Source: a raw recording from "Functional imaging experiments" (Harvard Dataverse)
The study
Two-photon imaging of one mushroom body output neuron type (MBON03, MBON04 or MBON22) in 27 tethered flies, each recorded in five 5-min trials: alone, before, during, 1 h after and 2 h after a second fly enters the arena. Housing (single or group) is inferred from file labels.

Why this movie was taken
It is trial 5 of 5 for one group-housed adult female Drosophila, head-fixed on an air-supported ball, 2 h after a second fly entered and still together; the fly's alone trial is the control. MBON04 (beta'2mp-bilateral) neurites express GCaMP6s and tdTomato. Three panels of one field: top, green, GCaMP6s (calcium); middle, GCaMP6s dF/F, black (0 or less) through purple and orange to pale yellow (1 or more), F0 being each pixel's 20th percentile in this movie, with dim pixels damped; bottom, magenta, tdTomato, calcium-insensitive structural marker. Single plane, 0.311 µm/pixel, orientation unknown; 300 frames 1.00 s apart, each the mean of 8 raw frames. Aligned on tdTomato and smoothed; exposed edges filled by reflection. Focal drift, deformation and bleaching are uncorrected, so changes shared with tdTomato may not be calcium. The authors excluded the first minute because laser onset appeared to affect fluorescence. No timed stimulus; walking and encounters are not shown.

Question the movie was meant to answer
Does calcium in MBON04 neurites change during this trial, and if so when, where, and independently of tdTomato?

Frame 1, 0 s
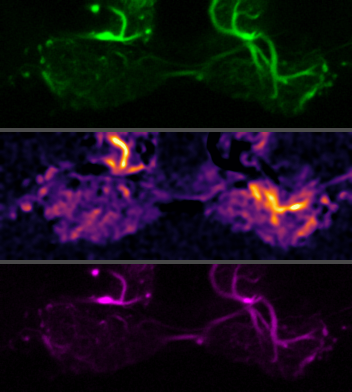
MBON04 is a mushroom body output neuron, probably one per hemisphere here. From other work, it is glutamatergic, has sparse dendrites among odour-coding Kenyon cells in the β'2mp compartment, where dopamine neurons adjust those synapses with experience, and sends dense axons to both hemispheres (PMC4273437). This plane cuts thick neurites, fine meshed arbors with beads at their lateral margins, and thin fibres crossing between hemispheres. The two dense arbors joined across the midline are probably mostly axon, and each may mix terminals of both cells, although this plane alone cannot prove it. When the cell depolarises, voltage-gated channels admit calcium and GCaMP6s brightens, slowly enough to blend spike bursts; tdTomato reports only how much neurite is in focus. The trial asks whether this neuron's calcium changes after two hours of company.

At the start, GCaMP6s is above its own baseline across both arbors, most strongly in the branches entering one arbor and in a short curved neurite of the opposite hemisphere. Yet the looping trunk and a midline fibre sit at or below baseline. Such a sharp split between connected branches is probably at least partly focal position, though local calcium remains possible. The laser-onset minute also makes this a poor resting reference, and a single frame cannot show whether tdTomato shares the pattern.

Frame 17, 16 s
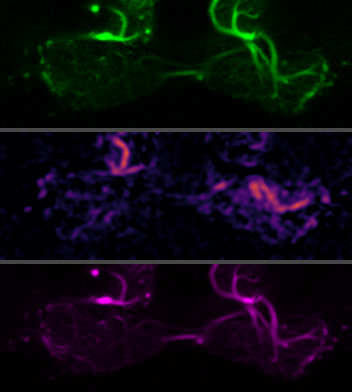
MBON04 probably lets its initial calcium elevation subside in both fine arbor meshes: GCaMP6s there falls by about a quarter within 16 s, to near baseline, and the arbor below the looping trunk looks higher mainly because its branches are still raised. tdTomato across the same meshes falls too, by roughly a tenth, so part of the decline is focus or bleaching, but the remainder is specific to GCaMP6s. Clearance by pumps and exchangers after reduced input would fit, but so would recovery from laser onset. The same fly's alone trial also starts with a mesh elevation that fades over this period, so the decline does not point to the other fly.

The thick branches do something different. Around 8 s the looping trunk and midline fibre rise above baseline while the curved neurite falls, then the pattern flips back by 11 s. tdTomato brightens in the trunk and dims in the curved neurite at the same time, so the plane probably tilted or moved through the tissue. This strengthens the focal explanation for the split between connected branches.

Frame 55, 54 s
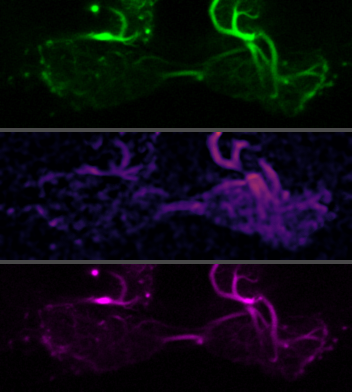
MBON04 probably has two brief calcium rises on both sides, the second lasting longer below the looping trunk. GCaMP6s in both meshes is near or below baseline at 22 s, lifts diffusely across both arbors at 35 s, most on the curved-neurite side, and fades by 41 s. Both are raised again from 46 s and peak near 51 s, strongest below the trunk; by 54 s that arbor is still up while the opposite mesh is back near baseline. Averaged over each mesh, tdTomato stays within a few percent between 22 and 54 s, so these rises are not simply more neurite in focus.

Shared input could drive both episodes, with local differences in input or clearance setting how long each arbor stays raised, but this is a guess. Repeated recovery argues against bleaching as the sole cause of the earlier decline. The curved neurite and trunk still alternate with tdTomato, and at 46 s the brain jumps through the plane: within a second the curved neurite surges, the trunk falls below baseline and a diffuse band appears between hemispheres. The second rise begins with this jump, so its onset is less certain than its 51 s peak. All this falls within the excluded first minute.

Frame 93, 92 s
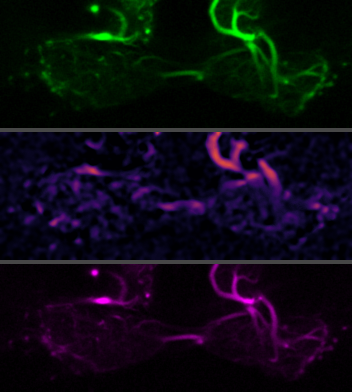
MBON04 probably lets calcium fall in both arbors, rise again on both sides near 68-70 s, and then settle to a lower level with a weak recovery. GCaMP6s in both meshes drops to a low point at 58 s, recovers first below the looping trunk, and spreads diffusely through both arbors by 70 s. It is back near its trial average at 71 s, and both meshes are nearly dark at 79 s. Across each mesh tdTomato changes far less, so calcium entry and clearance explain these swings better than focus. Fluctuating synaptic input could drive this, but no input is recorded.

The later lift is weaker evidence. Both meshes rise slightly at 86-91 s, mostly on the curved-neurite side relative to tdTomato, but at 92 s the faint signal below the trunk is matched by more tdTomato there, so it probably reflects focus.

The thick neurites still alternate: the curved neurite and branches entering the arbor are high at 60 and 73 s, the trunk and midline fibre at 67, 79 and 92 s. tdTomato shifts the same way, including an abrupt flip from trunk to curved neurite at 80 s, so brain movement through the plane, perhaps from the fly's own motion, explains this better than calcium.

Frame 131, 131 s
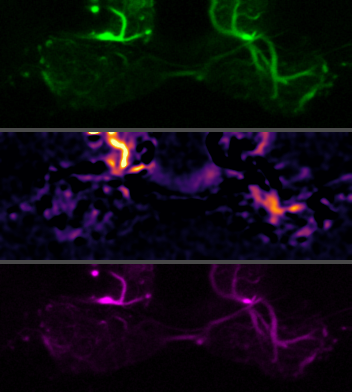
MBON04 probably clears calcium from both arbors together between 112 and 121 s, then partly recovers. GCaMP6s is slightly raised in both meshes at 108-112 s, falls on both sides from 114 s and reaches a low point at 120-122 s, nearly a fifth below its 112 s level. tdTomato averaged over the same meshes stays within about 3%, so loss of focus cannot explain it. The low spans opposite focal positions too: both meshes are dim at 116 s with the trunk high and at 121 s with the curved neurite high. By 125 s both have climbed most of the way back. A pause in shared input, with clearance outpacing entry, would fit, but no input is recorded. The small lift at 112 s is much less certain than this fall.

The most conspicuous change, at 131 s, is probably not calcium. The curved neurite and branches entering the opposite arbor's margin surge in GCaMP6s while the trunk falls below baseline; tdTomato brightens the curved neurite and dims the trunk too. A diffuse band between hemispheres appears with this shift, as it did weakly at 99 s, so tissue at another depth has probably entered the plane.

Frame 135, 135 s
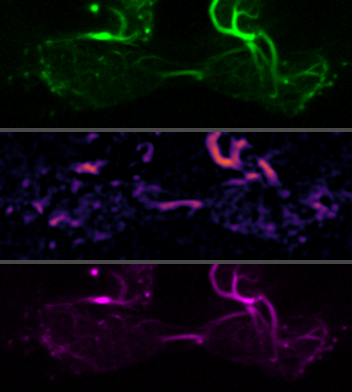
The brain around MBON04 probably moves back through the imaging plane here, with little clear change in thick-neurite calcium. Over about four seconds, GCaMP6s in the curved neurite drops from its peak to below baseline, while the opposite hemisphere's looping trunk and the midline fibre climb from below baseline to well above it. tdTomato follows both directions, and the diffuse band between hemispheres is gone by 133 s, supporting the reading that it was tissue from another depth. Halfway, at 133 s, trunk and curved neurite are about equal.

The meshes offer only weak evidence. On the curved-neurite side GCaMP6s lifts at 132-133 s slightly more than tdTomato, then fades, so a small calcium rise there remains possible. In the arbor below the trunk the lift moves from the lateral branches toward the midline by 134 s and weakens by 135 s, but tdTomato across that mesh rises by a similar amount. A tilting plane sweeping across the arbor explains that order better than calcium spreading through it.

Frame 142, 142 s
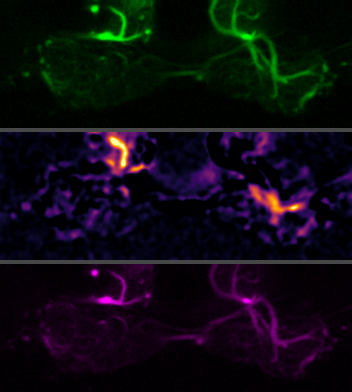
The brain around MBON04 probably jumps through the imaging plane twice, at 137 and 142 s, each within about a second, with a return to the trunk-high position between. At 142 s the curved neurite and the branches fanning into the arbor below the trunk surge in GCaMP6s, while the trunk and most of the midline fibre fall below baseline. tdTomato brightens and dims in the same places, and the diffuse band between hemispheres reappears, so calcium entry need not be involved. The fly's movement could cause such jumps, but it is not shown.

The arbor below the trunk probably also has a brief calcium rise near 137 s. GCaMP6s across its mesh is about a tenth higher than at 142 s, in a similar but more extreme position, while tdTomato in that mesh is no higher; the opposite mesh gains far less. The modest lifts in both meshes at 139 and 141 s are different: tdTomato rises there by about as much as GCaMP6s, so they are probably focal and need no synaptic explanation.

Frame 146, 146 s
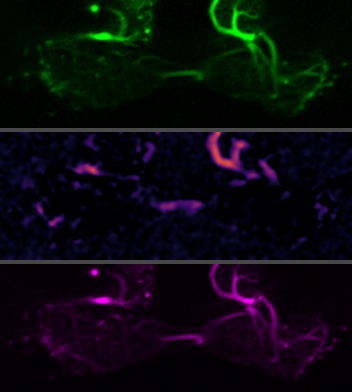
MBON04 probably clears calcium from both meshes here, after a small lift at 143 s, while the brain drifts back through the imaging plane. After the abrupt jump at 142 s, the return takes about three seconds: the curved neurite and the branches entering the arbor below the trunk fade, trunk and midline fibre are level with them at 144 s, then stand above baseline at 145-146 s. tdTomato shifts the same way, also where margin beads on the curved-neurite side brighten, so those beads need not be gaining calcium.

At 143 s both meshes lift more evenly than at 142 s, then weaken at 144 s and are nearly dark by 145 s. tdTomato averaged over the meshes does not fall with them between 143 and 145 s. At 146 s GCaMP6s is also well below its 141 s level on both sides with the trunk similarly high, and tdTomato has lost only about 4%, so most of that difference is probably calcium. Reduced shared input followed by clearance could do this, but no input is recorded.

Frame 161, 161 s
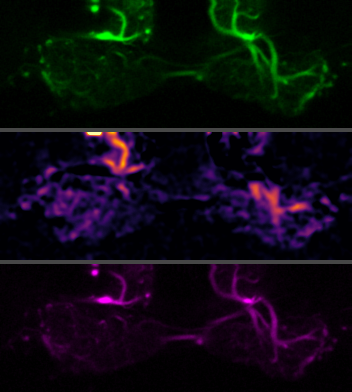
MBON04's fine meshes probably gain calcium in brief episodes here, most clearly on the curved-neurite side by 161 s. At 146, 153 and 159 s the trunk and midline fibre are similarly raised, yet the meshes differ: both nearly dark at 146 s, the lower mesh beneath the trunk lifted at 153 s, and patches of both up at 159 s. On the curved-neurite side, the mesh is weakly raised at 149 s but dark at 156 s, although that neurite is similarly bright. By 161 s GCaMP6s has risen across that arbor without matching tdTomato gain. Fluctuating input, partly separate for each hemisphere, could explain this, but no input is recorded and depth still matters.

The thick neurites still follow brain movement: between 159 and 161 s the curved neurite and the branches fanning below the trunk surge while the trunk falls below baseline, and tdTomato shifts likewise. The mesh rise at 161 s coincides with that shift, but its start at 159 s precedes it.

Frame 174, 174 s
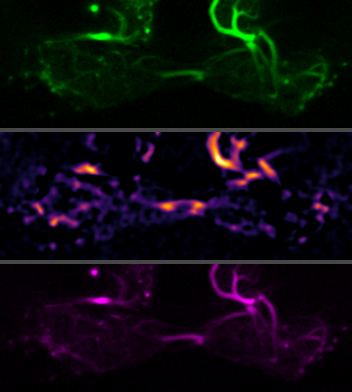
MBON04 probably has a bilateral calcium rise peaking near 163 s, followed by a smaller one near 170 s. At 163 s GCaMP6s lifts diffusely through both meshes, most on the curved-neurite side, while the thick neurites return to balance. That supports the rise begun by 161 s, since it grows as the focal shift partly reverses. Trunk and curved neurite are similarly balanced at 165 s, yet both meshes are dimmer, without an obvious tdTomato loss. Calcium clearance after a brief shared input would fit, but the input is a guess and mesh tdTomato remains faint. The curved-neurite-side mesh recovers by 170 s, with thick neurites positioned much as at 167 s, and is still up at 172 s.

From 172 s the brain probably moves through the plane again: trunk and midline fibre surge and the curved neurite falls below baseline, with tdTomato following. By 174 s the meshes are reduced to patches, some on tdTomato-bright margin beads, so their fading cannot be separated from this movement.

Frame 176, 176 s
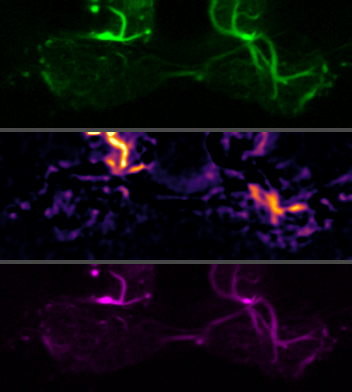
The brain around MBON04 probably jumps through the imaging plane again, with no clear calcium change in the thick neurites. The trunk-high position reached at 174 s holds at 175 s, easing only slightly. Within the next second, GCaMP6s surges in the curved neurite and in the branches fanning below the trunk, while the trunk and most of the midline fibre fall to or below baseline. tdTomato brightens and dims in the same places, and the diffuse band between hemispheres returns, as in the jumps at 131 and 142 s. A movement of the fly could cause this, but none is shown.

The meshes offer only weak evidence. Both are faintly and more evenly raised at 175 s, especially the lateral part of the arbor below the trunk, then patchy at 176 s. On the curved-neurite side the mesh is weaker than at 161 s, when that neurite was also high, which modestly supports calcium having subsided since then; depth may still differ.

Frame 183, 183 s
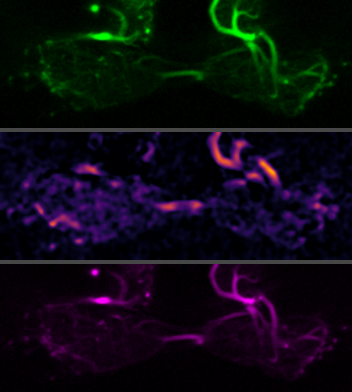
MBON04 probably gains calcium in both fine meshes, from 179 s on the curved-neurite side and a second later below the trunk, and this is strong evidence because the rise survives opposite focal positions. At 177 and 181 s the curved neurite and the branches below the trunk are raised while the trunk is low, yet both meshes go from nearly dark to diffusely bright in GCaMP6s, by about 15%. Those branches brighten as well, although their tdTomato does not, so calcium probably reaches them too. Trunk-favouring positions give the same contrast: both meshes are dark at 178 s, and at 183 s both are lifted, most on the curved-neurite side. tdTomato averaged over the meshes gains only a few percent. The rise dips at 182 s without returning to the 177-178 s low. Shared synaptic input could sustain it, but that is a guess.

The thick trunk and curved neurite still flip with brain movement, favouring the trunk and midline fibre at 178-179 and 182-183 s, with tdTomato following. The margin beads standing out at 183 s also brighten in tdTomato, so they are probably focal.

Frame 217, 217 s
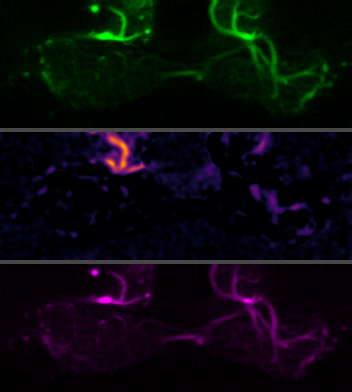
MBON04 probably lets calcium rise and fall repeatedly across both arbors, ending with a large bilateral fall. Both meshes peak at 184 s. At 189, 194 and 200 s the trunk is moderately high, and GCaMP6s in both meshes goes from raised to nearly dark and back. On the curved-neurite side tdTomato changes less; below the trunk some of the first drop is shared with it, but the recovery by 200 s is not. The midline fibre also dips slightly relative to tdTomato at 194 s, whereas the trunk simply follows tdTomato, so calcium probably reaches the fibre but need not reach the trunk.

The arbors then differ: around 202-205 s GCaMP6s stays up below the trunk while the curved-neurite-side mesh is low, and by 208 s both are raised. From 212 s both fall, and by 214-217 s they are more than a fifth below their 208 s level relative to tdTomato. They are dark with the trunk strongly high at 214 s and with the curved neurite surging at 217 s, so focus explains this fall poorly. A drop in shared input, with clearance outpacing entry, would fit, but no input is recorded. The thick-neurite flip and the diffuse band at 217 s are again matched by tdTomato.

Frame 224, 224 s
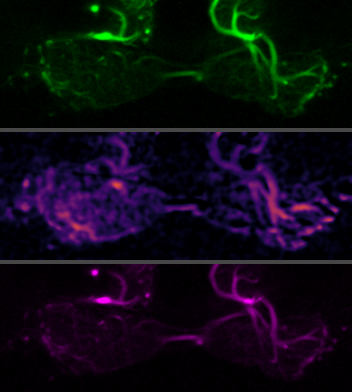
MBON04 probably gains calcium across both arbors here, most strongly in the curved-neurite-side mesh. That mesh is dark in GCaMP6s at 217-218 s, rises in patches from 221 s, then brightens abruptly and fills the arbor at 224 s. The arbor below the trunk rises mainly in its branches and lateral margin, with weaker mesh gain. tdTomato in the meshes does not rise comparably, and the branches below the trunk gain GCaMP6s with almost no change in tdTomato, so this is probably calcium rather than focus.

The trunk and curved neurite behave differently. Both stand modestly above their own baselines at 224 s, but so they did at 219 s, when the meshes were nearly dark, and their GCaMP6s still follows tdTomato to within a few percent. Being raised together therefore marks an intermediate focal position, and no calcium rise is needed there. The brain does move first, abruptly favouring the trunk at 219 s, then partly back by 221 s. Stronger input shared between the arbors could drive the mesh rise, with local differences in strength, but its source is unknown, and the sharpest margin streaks may still be focal.

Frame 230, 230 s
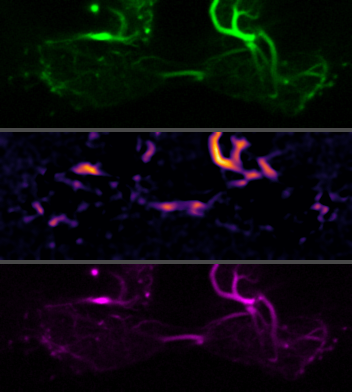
MBON04 probably clears much of its calcium rise here, after the rise first evens out between hemispheres. At 225-226 s the mesh below the trunk catches up in GCaMP6s, including toward the midline, while the curved-neurite-side mesh slowly weakens from its 224 s level. The midline fibre also brightens beyond its tdTomato by 226 s, so calcium probably reaches the crossing fibre slightly after the arbors. That staggered order would fit input arriving later or lasting longer on one side, but this is a guess.

At 227-228 s the brain moves through the plane: trunk and midline fibre surge and the curved neurite falls below baseline, with tdTomato following, so this surge is probably mostly focal. From 228 to 230 s the same structures stay in focus, yet the meshes fade nearly to baseline, losing roughly twice as much GCaMP6s as tdTomato. The branches below the trunk and the midline fibre also lose GCaMP6s relative to tdTomato, whereas the trunk dims only as much as its tdTomato. Pumps and exchangers removing calcium after input falls would explain the decline in the meshes and fine branches.

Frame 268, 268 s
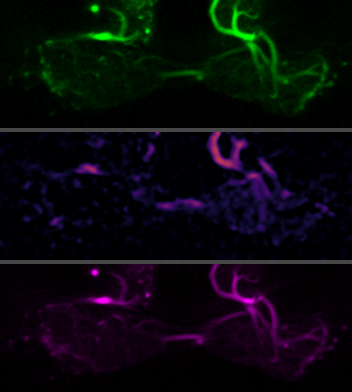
MBON04 probably has calcium rises confined to one arbor at a time, separated by low points and weaker bilateral rises. From about 236 to 241 s GCaMP6s fills the curved-neurite-side mesh while the mesh below the trunk stays dark, although the focal position changes in between. At 268 s, with the trunk again favoured, only the mesh and branches below the trunk are up. Mesh tdTomato shows no matching swap, so focus alone is a poor explanation. From other work, each MBON04 sends axons to both hemispheres (PMC4273437), and other output neurons synapse on those axons (PMC7909955). Local input onto the terminals is therefore one possible cause and separate drive to the two cells another; both are guesses.

At 249 s both meshes are dark while trunk and curved neurite are only weakly raised together. Their GCaMP6s still matches tdTomato, so this need not mean calcium fell in them. Both meshes are up again by 255 s, low near 260 s and up once more at 263-264 s. The branches below the trunk follow these changes beyond what tdTomato shows, consistent with calcium entry and clearance. Brain movement still governs the curved neurite and trunk.

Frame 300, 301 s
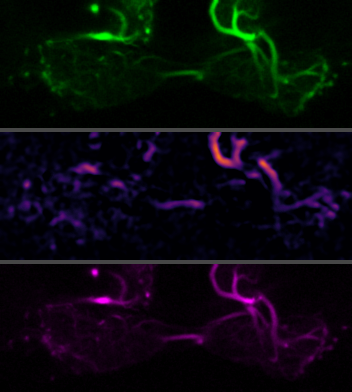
MBON04 probably has two calcium rises here, both reaching both arbors, and the second is prolonged. At 269-270 s both meshes and the branches below the trunk are raised, then low by 273-275 s. At 276 s the brain makes a very large jump through the plane: the curved neurite surges, the trunk falls below baseline, the diffuse band returns and tdTomato follows. The curved-neurite-side mesh then rises alone at 277-278 s and fills almost to the midline by 279 s, and by 281 s the mesh below the trunk is up as well. Both stay mostly above their low points until about 296 s, with a dip at 285 s and more signal on the curved-neurite side at 290-292 s, then fall by 298-300 s. With the trunk strongly high, the meshes are low at 273 s, raised at 288 s and low again at 299 s. tdTomato cannot account for this on the curved-neurite side and only partly does below the trunk. Staggered or locally different input could explain the order, but this is a guess.

Over the trial, the meshes probably show repeated calcium episodes of seconds to about twenty seconds, mostly shared between arbors, returning to low points rather than settling at a sustained level. Abrupt changes in the trunk and curved neurite follow brain movement. Linking the episodes to the other fly would need encounter times.

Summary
MBON04 collects Kenyon-cell input that, from other work, dopamine neurons adjust with experience, and sends dense axons to both hemispheres (PMC4273437). Calcium entering as it depolarises brightens GCaMP6s; pumps and exchangers then clear it.

Here the fine meshes had repeated calcium episodes, most lasting seconds. The initial elevation fell by 16 s, within the excluded first minute. Later rises came near 68-70, 161-172, 180-184, 208, 224-226, 255, 264, 270 and 279-296 s in both arbors, though often unequally. They were largely one-sided near 137, 203 and 268 s below the trunk and at 236-241 s on the curved-neurite side. The meshes reached shared low points at 58, 120-122, 145, 214-217, 230-233, 249 and 298-300 s, with no sustained level.

The trunk and curved neurite mostly alternated as the brain moved through the plane, with tdTomato following, most abruptly at 46, 80, 142, 176 and 276 s. The branches below the trunk, and more weakly the midline fibre, also carried mesh-like calcium changes.

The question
Largely yes for the meshes. Averaged over each arbor, mesh tdTomato is steady enough to compare, and the GCaMP6s-to-tdTomato ratio there ranges about 15% either side of its trend. The best evidence is 112-122 s, when both meshes fall by nearly a fifth while tdTomato stays within about 3%; 177 and 181 s, when they fill in similar focus; and 208-217 s, when they empty in opposite focal positions. Moments with closely matched thick-neurite tdTomato still differ in mesh ratio almost as much as random moments, so focus in those neurites explains little of it.

In the trunk and curved neurite, GCaMP6s follows tdTomato almost perfectly (correlation 0.98-0.99), so no calcium change is shown there. The same fly's alone trial has mesh fluctuations of similar size and the same initial decline, so this trial gives no sign that company increased them; one fly cannot exclude an effect.

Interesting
One-sided episodes: the two meshes mostly change together (ratio correlation about 0.76), but the curved-neurite-side mesh rose alone at 236-241 s and the mesh below the trunk at 203 and 268 s. In other work, MBON01, MBON29 and MBON30 synapse on MBON04's axon (PMC7909955), so local input to terminals could separate arbors that share axons. Moderate confidence in the asymmetry, low in its cause. Fast volumetric imaging of single labelled neurons would test it.

Compartmentalised calcium: mesh and branch signals changed while the trunk and curved neurite matched tdTomato, even at 224 s. Fine processes can show larger calcium changes for the same spikes, so electrical isolation is not required. Moderate confidence. Voltage imaging in mesh and trunk would separate these.

Abrupt brain jumps: the brain often switched position within about a second, with a diffuse band appearing between hemispheres at 46, 131, 142, 176, 217 and 276 s. Mesh calcium showed no consistent change around such jumps. In other work walking, but not grooming, activates most brain regions (PMC10168698), so these jumps need not mark walking. Movement is fairly certain, its cause a guess. Synchronised video could test that.

